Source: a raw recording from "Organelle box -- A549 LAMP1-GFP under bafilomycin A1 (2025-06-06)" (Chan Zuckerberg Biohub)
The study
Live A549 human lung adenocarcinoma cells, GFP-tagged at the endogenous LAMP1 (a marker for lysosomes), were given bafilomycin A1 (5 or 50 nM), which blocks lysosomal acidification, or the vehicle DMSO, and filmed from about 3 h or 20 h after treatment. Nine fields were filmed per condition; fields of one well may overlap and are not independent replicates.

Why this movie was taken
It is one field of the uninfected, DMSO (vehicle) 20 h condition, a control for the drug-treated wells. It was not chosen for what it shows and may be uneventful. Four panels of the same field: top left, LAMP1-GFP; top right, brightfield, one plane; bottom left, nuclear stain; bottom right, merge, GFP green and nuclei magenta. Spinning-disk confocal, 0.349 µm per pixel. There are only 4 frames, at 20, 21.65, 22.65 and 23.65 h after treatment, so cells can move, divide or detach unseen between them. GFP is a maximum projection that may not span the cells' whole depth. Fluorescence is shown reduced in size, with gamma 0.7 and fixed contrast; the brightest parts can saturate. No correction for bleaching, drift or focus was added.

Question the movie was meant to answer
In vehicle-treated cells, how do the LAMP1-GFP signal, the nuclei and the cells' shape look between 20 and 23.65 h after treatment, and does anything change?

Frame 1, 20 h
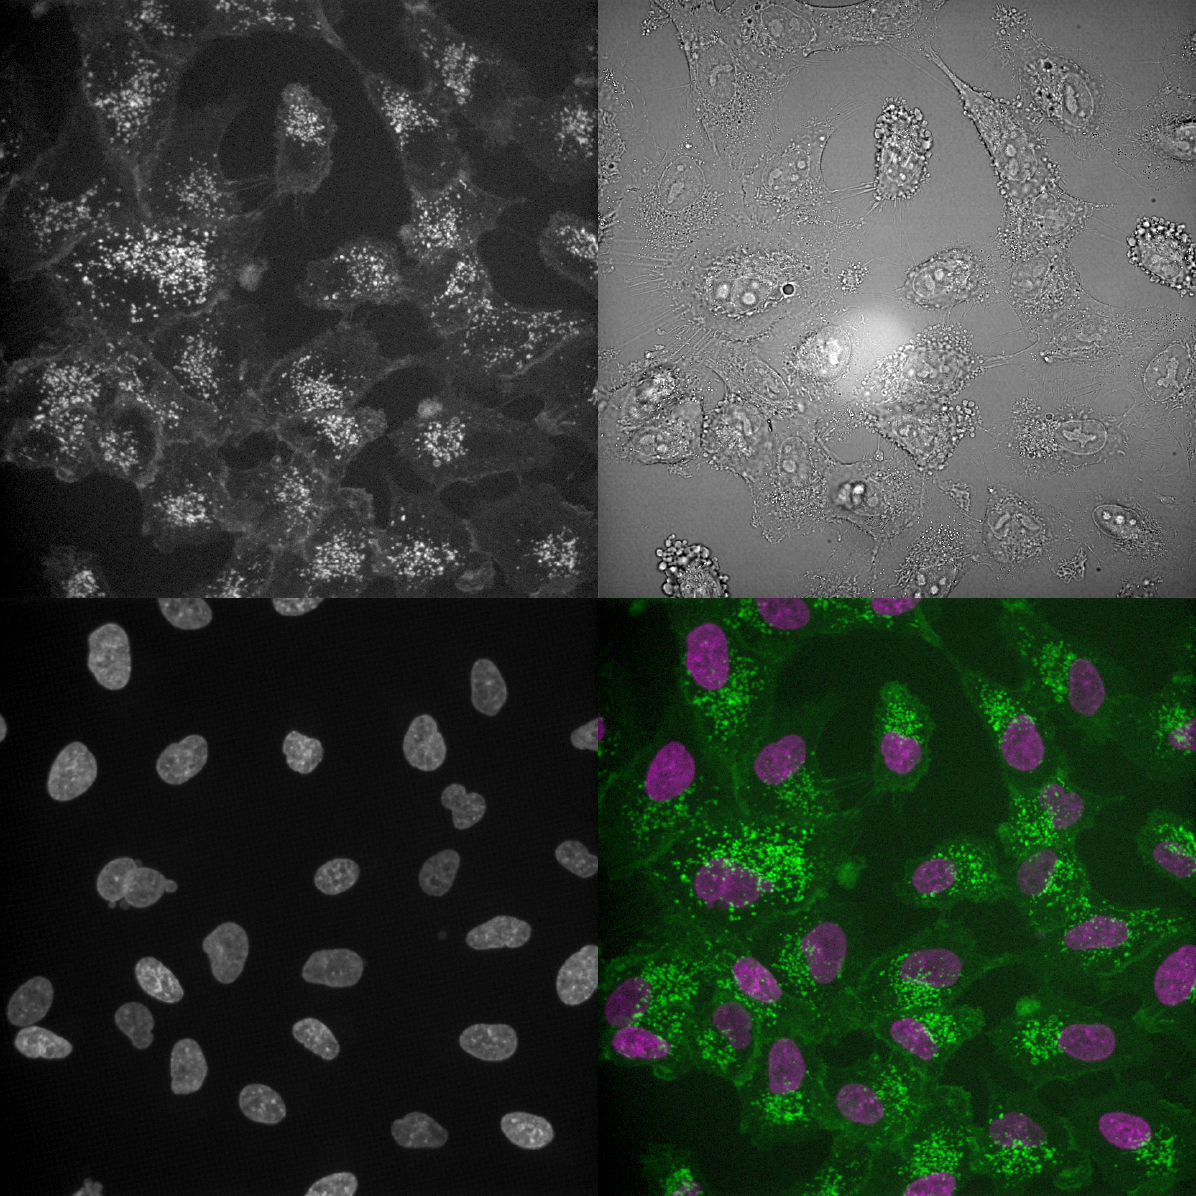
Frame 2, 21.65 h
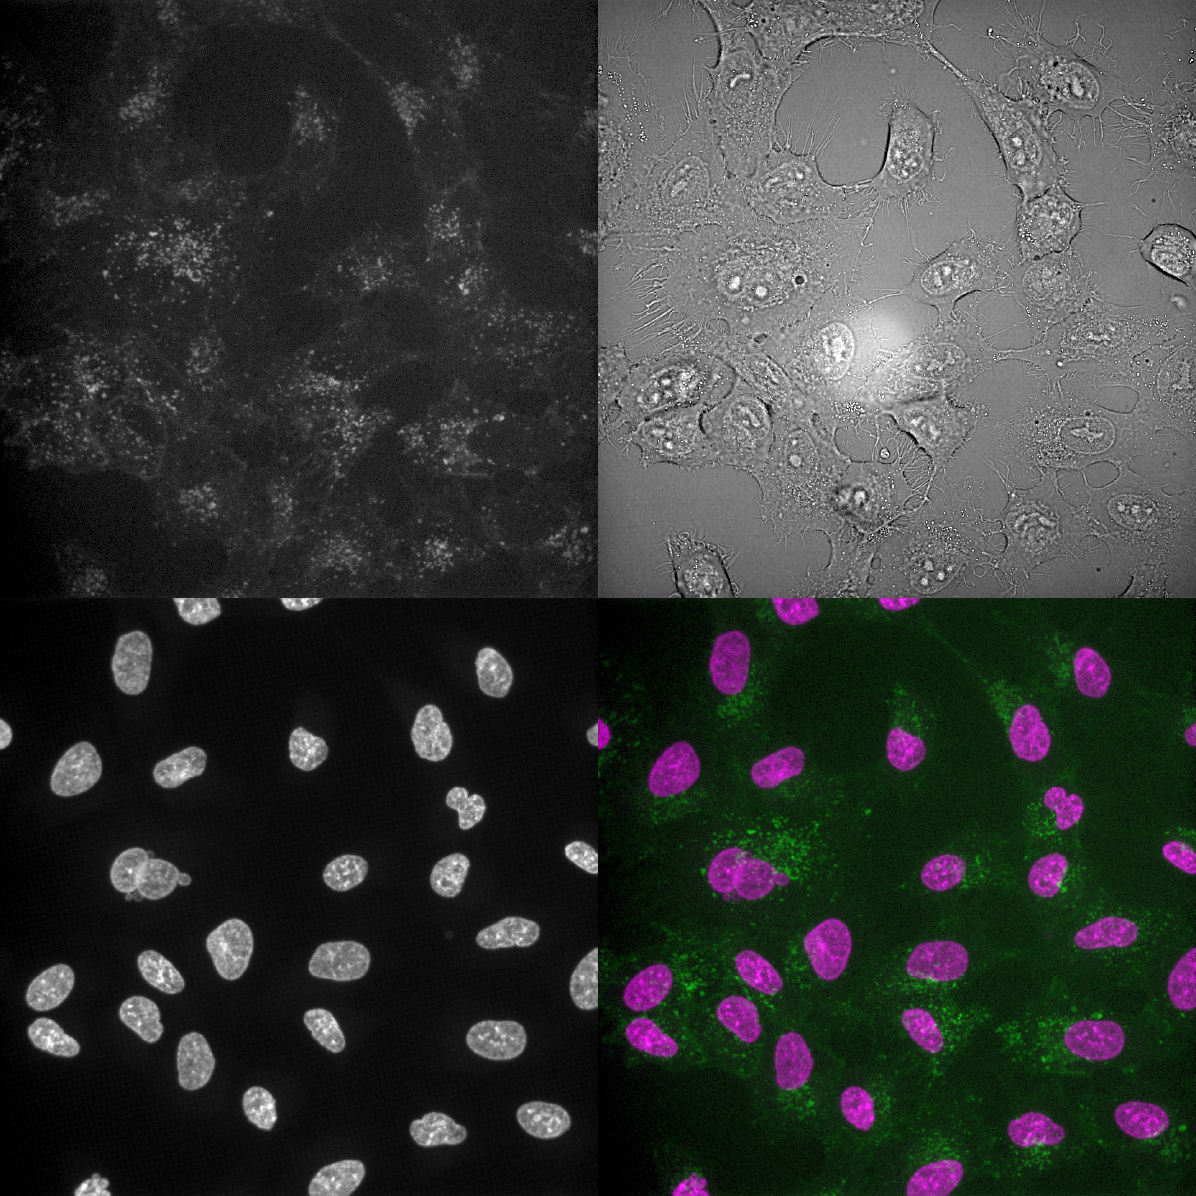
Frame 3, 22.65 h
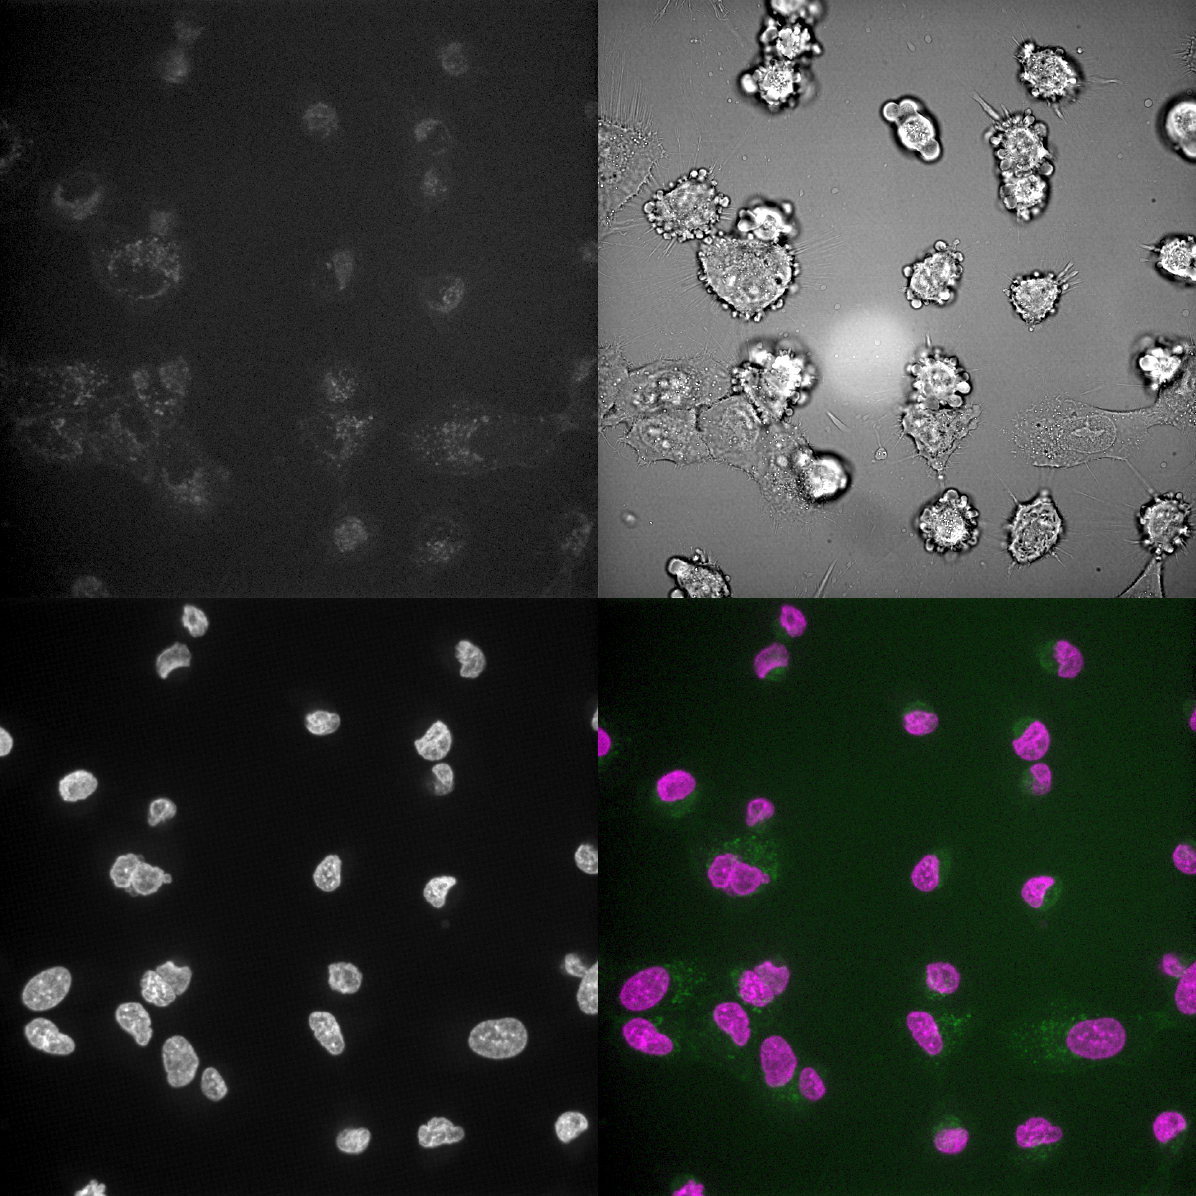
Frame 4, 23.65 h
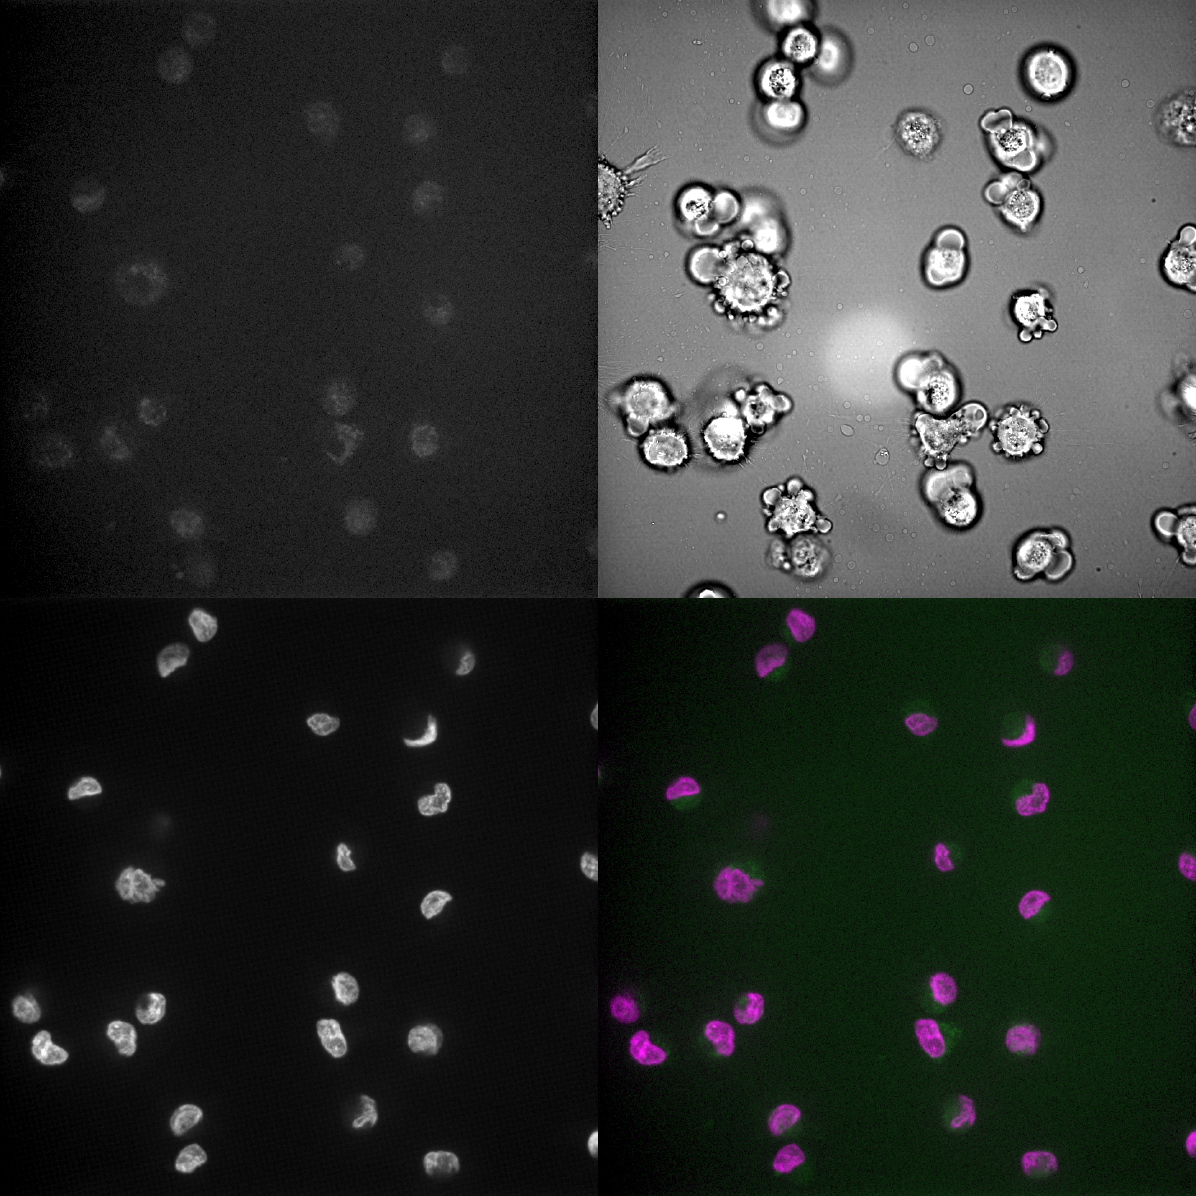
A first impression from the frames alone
Vehicle-treated cells collapse almost completely within two hours, in two waves. Seen: cells are spread at 21.65 h. Most are rounded and blebbed at 22.65 h, and the remaining flat cells have rounded by 23.65 h. This is unexpected in a DMSO control. From the earlier notes: a separate field of the same well stays mostly spread, and an overlapping field collapses first in the shared area. Inference: cumulative light damage in dye-loaded cells explains this better than DMSO, but the light dose is not recorded. If drug-treated wells overlap in the same way, their late frames could show the same injury and be misread as a bafilomycin effect.

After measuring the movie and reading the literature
Vehicle-control cells collapse, probably from imaging light
In this vehicle-treated field every cell that could still be followed had rounded up by the last frame, and because cells tended to collapse sooner where fields overlap and where fluorescence had faded more, imaging light is the likeliest cause, though this was not tested directly.

First, what could not be tested: there is no unexposed area, no dye-free well, no recorded dose and no map of all nine fields. And one test came out against a strong form of the claim: collapse does not switch sharply at the overlap edge. The cause is therefore inferred.

What is seen is plain. Vehicle-treated cells are spread at 21.65 h, mostly rounded and blebbed an hour later, and none is flat at 23.65 h. Of 18 nuclei still trackable at the end, all sit in rounded cells and 16 have shrunk below three quarters of their starting area; 7 of the original 25 were lost. Brightfield is one plane, so projection did not create this. Whether there were two waves cannot be told from two intervals.

Light damage remains the best explanation, at about 72%. Field 000001 shares 56% of its area with the main field. At frame 3, 12 of 13 of its cells inside the shared area had rounded against 2 of 7 outside. Shared cells are about a quarter dimmer in one field than in the other at matched distance from the centre, as one pass bleaching the next would give. Across 64 unique well-01 cells, those losing more GFP before rounding rounded sooner (AUC 0.86; within-field permutation p = 0.001).

The evidence is not all one way. By nuclear area the contrast in 000001 is not significant at frame 3 (7/13 against 1/7). In the main field, 6 of 8 cells outside the known overlap had also rounded, which needs an unopened neighbour to explain. Outside cells in 000001 largely follow by frame 4 (3/7 to 6/7 depending on measure). GFP loss is not significant within 000002 or 002002 alone, and low starting GFP predicts collapse about as well as GFP loss. Mass collapse is confined to well 01, so a well fault or gradient, alone or sensitising cells, stays open at about 16%.

DMSO alone is unlikely, since only 2 of 22 nuclei shrank in field 002002 of the same well. Dye toxicity without light is unlikely, because the stain brightens in surviving fields too.

The one bafilomycin field opened does not share the collapse (1/32 shrunk); other drug fields were not seen. The practical point is that in the three collapsing well-01 fields GFP fell to about half by frame 2, so late frames of these fields are poor baselines.

The record is silent on this. Dose-dependent light damage with bleaching is known (PMC11567556; PMC12738901). This is a quality warning, not new biology.

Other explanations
1. Well-01 fault or local gradient (temperature, CO2, evaporation, medium): about 16% as main cause. For: mass collapse only in well 01 of three wells; left-right trend without a step at the overlap edge. Against: 2/22 in field 002002 of the same well; GFP loss precedes rounding. Could also sensitise cells to light. Test needed: unexposed part of the well; not available.
2. Nuclear-dye toxicity without light: about 5%. For: nuclear signal rises 1.81-fold in main. Against: it also reaches 2.22-fold in the spread DMSO 3 h field and 1.91-fold in 002002 by frame 3. Test needed: dye-free well; none. Dye as light sensitiser is part of the main explanation and untested.
3. DMSO toxicity: about 3%. Against: spread at 21.65 h; 2/22 in 002002. Test needed: no-vehicle well; none opened or listed.
4. Pre-existing weak or LAMP1-dim cells, or death spreading from neighbours: about 4%. For: dim cells rounded sooner (AUC 0.80). Against: starting signal is weak in 000001 (0.64) and reversed in 002002 (0.12, one positive cell); local density AUC 0.49.
5. Focus, drift or display artefact for rounding: excluded.

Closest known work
Nearest opened: PMC11567556 (passages). Same: light-dose-dependent damage progressing towards apoptosis, bleaching at high dose, blebbing listed as a known sign of phototoxicity. Differs: organoids, controlled doses. Left as new: only that this archive's vehicle control shows such collapse, with a partial link to tile overlap.
PMC12738901 (opened, passages): wavelength- and dose-dependent damage in CHO and HeLa, near-UV worst, stress rounding distinguished from mitotic rounding. Differs: controlled exposure, mitotic delay.
PMC11468280 (opened, passages): low-dose Hoechst imaging tolerated at 4x; phototoxicity not excluded at high-resolution objectives. Differs: no collapse; dye here unnamed.
PMC6392149 (not opened, abstract only): Hoechst as photosensitiser.
One search on overlap-zone damage returned mainly stitching and image-processing papers.

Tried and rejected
Sharp edge at the overlap boundary: rejected; scanning the cut gave a gradual trend. Overlaps of 000002 and 002002: none found down to 2% in three channels, so no exposure map. Nuclear brightening as dose meter: AUC 0.75 pooled but 0.65 (p = 0.32) in 000001, and it rises in surviving fields. Starting puncta signal: predicts rounding pooled (AUC 0.80), strongly in 000002 (0.90), weakly in 000001 (0.64), reversed in 002002 at frame 3 (0.12, one positive) and at frame 4; kept as an unresolved confound. Local density: AUC 0.49. Same injury in drug wells: not seen in the one drug field opened (1/32 shrunk; 6/27 exceed the looser texture threshold, which overcalls), other drug fields not seen. Brightfield is about 5% differently scaled from fluorescence and was corrected.

